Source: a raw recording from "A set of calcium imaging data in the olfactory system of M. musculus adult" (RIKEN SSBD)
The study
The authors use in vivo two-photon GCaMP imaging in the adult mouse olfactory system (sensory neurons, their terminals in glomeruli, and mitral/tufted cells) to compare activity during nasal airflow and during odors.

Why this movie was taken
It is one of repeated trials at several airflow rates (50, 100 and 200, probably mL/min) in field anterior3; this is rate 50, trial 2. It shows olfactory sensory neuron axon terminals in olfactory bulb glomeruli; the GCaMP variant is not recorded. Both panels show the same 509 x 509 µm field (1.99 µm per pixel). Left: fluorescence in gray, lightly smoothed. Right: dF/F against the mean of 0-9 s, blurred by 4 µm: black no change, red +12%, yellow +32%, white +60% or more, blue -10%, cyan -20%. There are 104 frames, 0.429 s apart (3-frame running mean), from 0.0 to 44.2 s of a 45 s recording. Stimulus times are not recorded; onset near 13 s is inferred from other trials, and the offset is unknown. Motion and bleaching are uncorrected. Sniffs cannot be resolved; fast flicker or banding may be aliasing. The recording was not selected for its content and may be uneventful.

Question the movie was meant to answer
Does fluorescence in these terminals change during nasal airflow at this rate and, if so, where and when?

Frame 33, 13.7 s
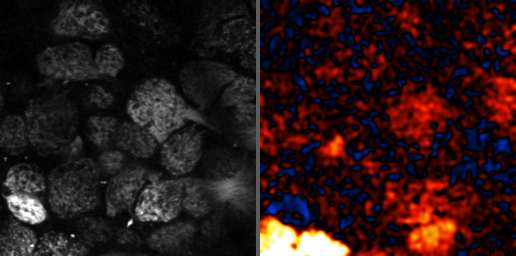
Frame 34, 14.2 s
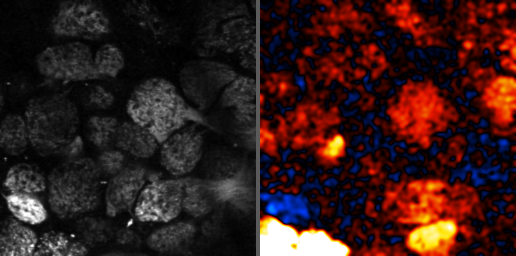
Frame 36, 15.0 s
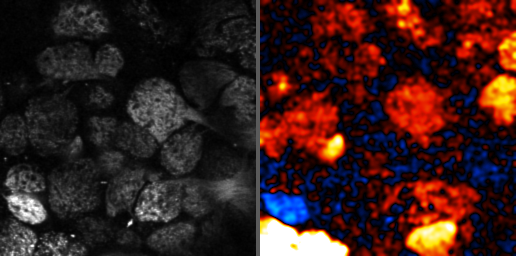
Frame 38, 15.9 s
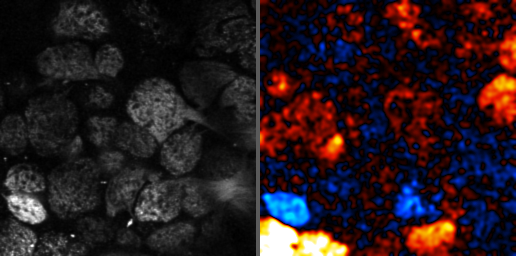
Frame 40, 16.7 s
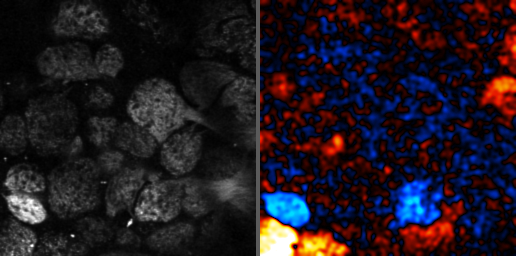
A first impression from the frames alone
Excitation reverses to a deficit during the probable airflow and outlasts it by many seconds. Seen: this glomerulus rises by about 15% near 14.6 s, is below baseline by 15.9 s, and holds about -10 to -15% across its tuft. Unlike the brightest glomerulus it does not rebound at 24 s; it stays near -7 to -10% past 33 s and a lower core is still low at 44.2 s. The loss stops at the border of its dimmer neighbour. Inference: adaptation below the tonic firing level, an afterhyperpolarisation in the sensory neurons, or slow local presynaptic inhibition could do this. Acidification of active terminals could also dim GCaMP. Different recovery times in the two suppressed glomeruli suggest at least two suppression mechanisms. The late lower-core residue is weaker evidence because tissue shift is plausible there.

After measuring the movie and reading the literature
One glomerulus flashes brighter, then stays dim
When air flows through a mouse's nose, one cluster of smell-nerve endings brightens for about two seconds and then turns dimmer than before for many seconds; in the three low-airflow recordings examined, the last of the dimming sits mainly in a bright core, for reasons not yet known.

What cannot be tested comes first: these files have no static marker, z-stack, acquisition times, drug or second animal, so the cause stays open and everything below concerns one glomerulus in one field.

The first reader saw a textured glomerulus brighten and then stay dim. That is real. In the main movie it peaks at +16.8% at 14.6 s, crosses zero at 15.4 s, holds near -15% at 18-22 s and is -7% at 40-45 s, against a pre-stimulus SD of 1.5%. Across six movies it is the lowest of nine regions after 24 s in six of six, but in the rate-200 movie the excess over the field is only about 3%. Reversal during the probable flow occurs in five of six; at rate 200 it comes near 24 s.

The glomerulus also changes between movies. Its resting fluorescence is 60.6, 60.0, 52.7, 47.9, 40.4 and 39.1 in file order, with no such decline elsewhere. What goes is a coarse bright core. I followed core and remainder separately. The early peak lies in the remainder in six of six movies. Mid-trial both fall. The late deficit lies in the core and not the remainder in three of three rate-50 movies and in 100_4, but in the remainder in 100_1 and 200_4, where little core is left. In the main movie the late core value is -0.24 (95% interval -0.28 to -0.21) after allowing for lateral shift and blur. At rate 50 the core changes at 14-15 s, better fitted by a step than a line, narrowly in one movie.

I therefore favour two overlapping signals: an airflow excitation with an undershoot, and a resting signal in part of the glomerulus that falls at airflow and recovers incompletely. The spatial difference is seen; that the core is tonic calcium is inferred.

Three results count against a simple ratchet. In 50_1 the core regains half its loss. The core ratio matches between the only adjacent pair (2.83, 2.84), yet later gaps are larger than most drops seen within a trial, so core is probably lost outside the recorded bouts too. And a slow local change of focus would load on the same map; the texture correlation of 0.99 within a trial does not exclude it. One population adapting, presynaptic inhibition and acidification remain, in falling order of likelihood. Recovery times do not prove two mechanisms.

The nearest paper opened, PMC13116878, reports resting glomerular activity that depends on airflow, but similar within a glomerulus and stable for days. Mixed glomeruli and suppression below baseline are also in print. What is left is their combination under airflow. The probable source paper was not readable.

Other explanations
1. Adaptation or after-hyperpolarisation of one uniform population (0.25 as sole cause). For: rise, reversal, undershoot; the glomerulus below also undershoots (-11 to -14% at 24-27 s at rate 50) and the large one by up to -8%. In 100_1 and 200_4 the late loss is in S, as this predicts. Against: in 3 of 3 rate-50 movies late loss and early rise have different maps.
2. Local axial shift of the core (0.2 for L). For: a slow change of plane would give the same map within and between trials; texture correlation with 50_1 falls to 0.78 in the target, about 0.93 in neighbours; within-trial r cannot exclude it; in 50_2 the blur term is small but non-zero (0.06 [0.02,0.11]). Against: L is 90% one-signed while neighbours are balanced; neighbours a few um away do not change; L survives the gradient and blur terms.
3. Presynaptic GABA-B/D2 inhibition (0.15). For: sharp border; reported as intraglomerular (PMC7335155 citing McGann 2005). Against: loss beyond 20 s. Untested.
4. Acidification dimming GCaMP (0.05). Against: the glomerulus below, excited to +80%, is -2% by 40 s.
5. Photobleaching (0.05). Against: step; the brighter glomerulus does not run down (177 to 173).
6. Brightness effect of the display or analysis (0.05). Against: bright-v-dim splits of seven other regions show no repeated pattern, though nbR in 50_4 differs by 6.6 points at 36-44 s.
7. Two mechanisms inferred from different recovery times (first reader): not established; a mixture also looks slow.
8. Flow-rate dependence: confounded with baseline run-down in file order.

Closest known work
Nearest opened: PMC13116878 (passages). Same: resting glomerular activity that depends on nasal airflow and slightly on ambient odour. Differs: awake mice, ratiometric sensor; activity similar within a glomerulus and stable over days; no biphasic response or fading core in the passages read. What is left as new: a rise and a late loss occupying different parts of one glomerulus under airflow.
PMC6265328 (passages): functional microdomains in mouse glomeruli from mixed sensory axons, 4.8% of glomeruli in OMP+/-, 24.7% in OMP-/-. Same: separate signals in one glomerulus. Differs: odour tuning.
PMC8059884 (passages): glutamate input below baseline, attributed to sensory adaptation, receptor inhibition or reduced external tufted drive. Differs: odour, postsynaptic sensor.
PMC7335155 (passages): inhibitory responses in sensory terminals and somata. Differs: odour.
PMC4585128 (passages): peripheral habituation lasting minutes after 30 s odour. Differs: response size, not resting level.
PMC8270923 (passages): mostly homogeneous presynaptic activity in Xenopus glomeruli, inhomogeneity inducible.
Inagaki 2020 (Cell Rep): citation only, not opened.

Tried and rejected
Rejected as causes: lateral motion, saturation in the target, field drift, steady bleaching, noise (about 10 SD).
Could the processing have made it? The 3-frame running mean blurs times by about 0.4-0.9 s but cannot make a deficit of over 20 s; smoothing, gamma and fixed contrast act alike on all regions and the comparison regions lack it; results do not use the right panel. A single plane cannot exclude a local focus change. L and S are difference maps of averaged baselines: L has no weight in 200_4 by definition, and any change along the cross-trial direction, including focus, will load on it.
Not used: Spearman of brightness with deficit (-0.01 to -0.39), which gives no general rule; rate dependence (confounded).
Against or awkward: L wobbles before stimulus, up to +0.07 in 100_4; pre-stimulus slopes of L per 10 s -0.07, +0.04, -0.03; step margin small in 50_4; lower-core mean rises from 73.1 (end 50_1) to 74.3-76.9 (start of 50_2) before normalisation; 100_1 and 200_4 late loss is in S.
Untested: 50_3, 100_3, other fields and animals.

